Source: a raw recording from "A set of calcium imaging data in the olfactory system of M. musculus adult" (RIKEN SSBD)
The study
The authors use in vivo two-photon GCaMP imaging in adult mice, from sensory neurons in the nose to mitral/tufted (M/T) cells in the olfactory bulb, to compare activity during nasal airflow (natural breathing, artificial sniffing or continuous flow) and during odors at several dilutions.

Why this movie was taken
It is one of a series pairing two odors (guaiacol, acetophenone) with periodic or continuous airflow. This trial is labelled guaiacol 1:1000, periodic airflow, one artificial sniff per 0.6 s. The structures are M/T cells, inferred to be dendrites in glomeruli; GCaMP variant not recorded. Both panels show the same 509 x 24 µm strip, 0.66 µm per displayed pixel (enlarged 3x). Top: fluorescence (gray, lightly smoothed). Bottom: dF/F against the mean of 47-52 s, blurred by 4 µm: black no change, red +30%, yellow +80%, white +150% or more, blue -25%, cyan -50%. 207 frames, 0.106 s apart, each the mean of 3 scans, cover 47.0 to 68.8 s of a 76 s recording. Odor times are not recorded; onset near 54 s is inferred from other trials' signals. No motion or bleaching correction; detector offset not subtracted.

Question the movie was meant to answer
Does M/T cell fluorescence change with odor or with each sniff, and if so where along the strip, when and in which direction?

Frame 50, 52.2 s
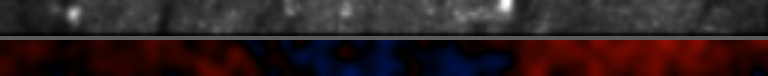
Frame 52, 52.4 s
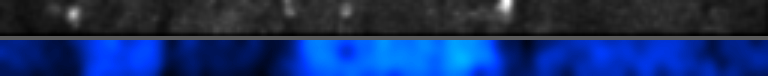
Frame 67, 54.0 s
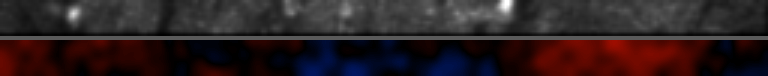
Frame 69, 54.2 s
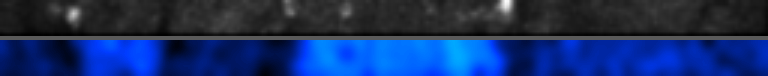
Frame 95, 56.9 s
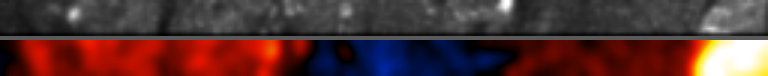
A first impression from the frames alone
Central dendrites fire about one frame (up to 0.1 s) earlier in the sniff cycle during odor. Seen: 17 frames span almost exactly three sniffs, so frames 17 apart share a sniff phase. On the falling side, the center is near average before odor at frames 16, 33, 50 and 67 (48.6-54.0 s), but clearly below average, roughly 15-20%, at phase-matched frames 101 and 118 (57.6, 59.4 s). On the rising side it is only slightly raised at frames 36 and 53 (50.7, 52.5 s), but about 40% up at matched frame 121 (59.7 s). Rise and fall both come early, so this is a timing shift and not just a weaker or narrower response. By matched frame 203 (68.4 s) the center is near average again, which argues against slow drift between sniff and frame clocks. Inference: the far block's doubled lag in the earlier notes may partly be the center moving forward. At frame 121 the far block is near average, where it was about 20% low at frames 36 and 53, so it does not simply show the same waveform delayed. Odor-driven input with a shorter latency may have replaced airflow-driven input in the center.

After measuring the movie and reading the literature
Odor shifts one glomerulus's sniff response 30 ms earlier
During guaiacol, one presumed glomerulus responds about 30 thousandths of a second earlier in 7 of 8 sniffs, and again in 8 of 8 sniffs of a repeat trial, while its neighbors move earlier, later or hardly at all, roughly as expected if airflow and odor rhythms add together.

No airflow or odor-valve trace comes with these recordings, so absolute timing depends on a sniff clock fitted before odor. Relative timing between units does not.

Seen. Before odor, most units along the strip pulse once per artificial sniff, each at its own moment. During guaiacol the central block comes earlier by more than 10 ms in 7 of 8 sniffs here and 8 of 8 in replicate movie 47, against 0 of 12 pre-odor sniffs in each trial. The shift is about 30 ms, a third of a frame, not up to a whole one. Rise, peak and fall all advance, the fall most, with almost unchanged amplitude. Simulated three-scan averaging does not produce such a shift.

The first reader's evidence was weaker than it looked. Frames 17 apart are not exactly three sniffs apart; the slip alone predicts -5% at frame 101 and +18% at frame 121, where the movie shows -14% and +46%. The near-average frame 203 does not exclude drift. The widening lag of the far block is mainly its own delay of about 80 ms, in 8 of 8 sniffs of both trials.

Other units move differently: far-left, right and the 175-270 px block about 65, 50 and 80 ms earlier, left only 7 ms later. A common clock jump cannot do this.

Explanation. In continuous air, guaiacol pulses alone drive a rhythm. Adding each unit's air-alone rhythm to its odor-only rhythm, with two weights and one offset shared by all six units, leaves 8-9% of power unexplained, against 53-54% for a common shift. The correct unit assignment is the best of 720 permutations in both trials, and acetophenone references fail. With the center left out, its predicted shift is -46 and -40 ms; observed -31 and -29. Five of six units have the predicted direction. The airflow part keeps about half its weight, so the reader's 'replaced' should read 'mixed with'.

Against this: the test was devised after seeing the data and rests on one odor-only trial and one field; it overpredicts center amplitude and shift, underpredicts another block's amplitude, and gets the left block's small sign wrong. Inhibition may shape the early fall. Whether mixing occurs in sensory axons or in the bulb is untested. A post-odor lag appears, but its size and duration depend on the clock and reference.

Nearest paper opened: PMC7378796, which reports odor-evoked phase advance in putative mitral cells. Advance itself is therefore known; opposite shifts explained by air-plus-odor summation were not found in what I could read. The probable source paper, cited as 'Mechanosensory-based phase coding of odor identity', could not be opened and may already report it.

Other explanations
1) Circuit effect: odor-evoked inhibition or depolarization retimes firing. FOR: fall advances more than rise (-49 vs -24 ms), center suppressed after odor, mitral phase advance is known, and the sum misses center and L2 amplitude. AGAINST: the six-unit pattern is mostly predicted without it. About 20% as main cause; may coexist and could implement the reduced weights.
2) Odor valve changes the airflow clock. AGAINST: left moves only +7 ms while others move -80 to +80; center minus left shifts without any clock; a common shift leaves 53-54% unexplained. A change in airflow shape that acts differently per unit, or a small common offset, cannot be excluded without a trace or blank-valve trial. 4%.
3) Sampling, 3-scan averaging or display. Simulation with the same averaging: unchanged timing recovers 0.2 ms, including changed amplitude and baseline; a true -30 ms recovers -29.7. Frame slip explains part of the reader's frame comparison only. Under 1%.
4) Neuropil bleed: nearly uniform over the block, smallest at the left edge, where it borders an advancing unit. About 1%.

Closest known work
PMC7378796 (opened), nearest: in anesthetized mice, putative mitral cells move from 268.6 to 206.7 ms after inhalation during excitatory odors, earlier at higher rates; putative tufted cells hardly move (150 vs 160 ms). It credits mitral phase advance to Fukunaga 2012 and Igarashi 2012. Same: odor advances sniff-locked M/T activity. Differs: spikes of single cells; here dendritic calcium, artificial sniffs, about 30 ms with little gain in amplitude, and a neighbor delayed. Left as new against it: opposite shifts in one strip and their fit by air plus odor rhythms.
PMC8059884 (passages): glutamate input latency to M/T dendrites differs by glomerulus and odor; supports the ingredient, does not test air plus odor.
PMC6597857 (passages): artificial inhalation; clean-air responses too rare to compare latency.
PMC8691435 (abstract only): in honey bees, air and odor response codes superpose. Similar idea; other animal, no sniff phase.
Iwata 2017: not opened.

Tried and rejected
17-frame matching (slips about 3 ms per step). Clock choice: shift survives 0.5981-0.5990 s. Frame averaging: simulated, cannot create the shift. Common clock shift: 53-54% unexplained. Wrong-odor references: 35-43% unexplained. My earlier statement that the inputs do not simply add: full-weight addition is rejected, but a reduced-weight sum fits. Baselines differ between trials (center 104 in continuous air, 205 in periodic), so dF/F must not be compared across them; absolute units were used. A secure long post-odor lag: rejected as clock-dependent.

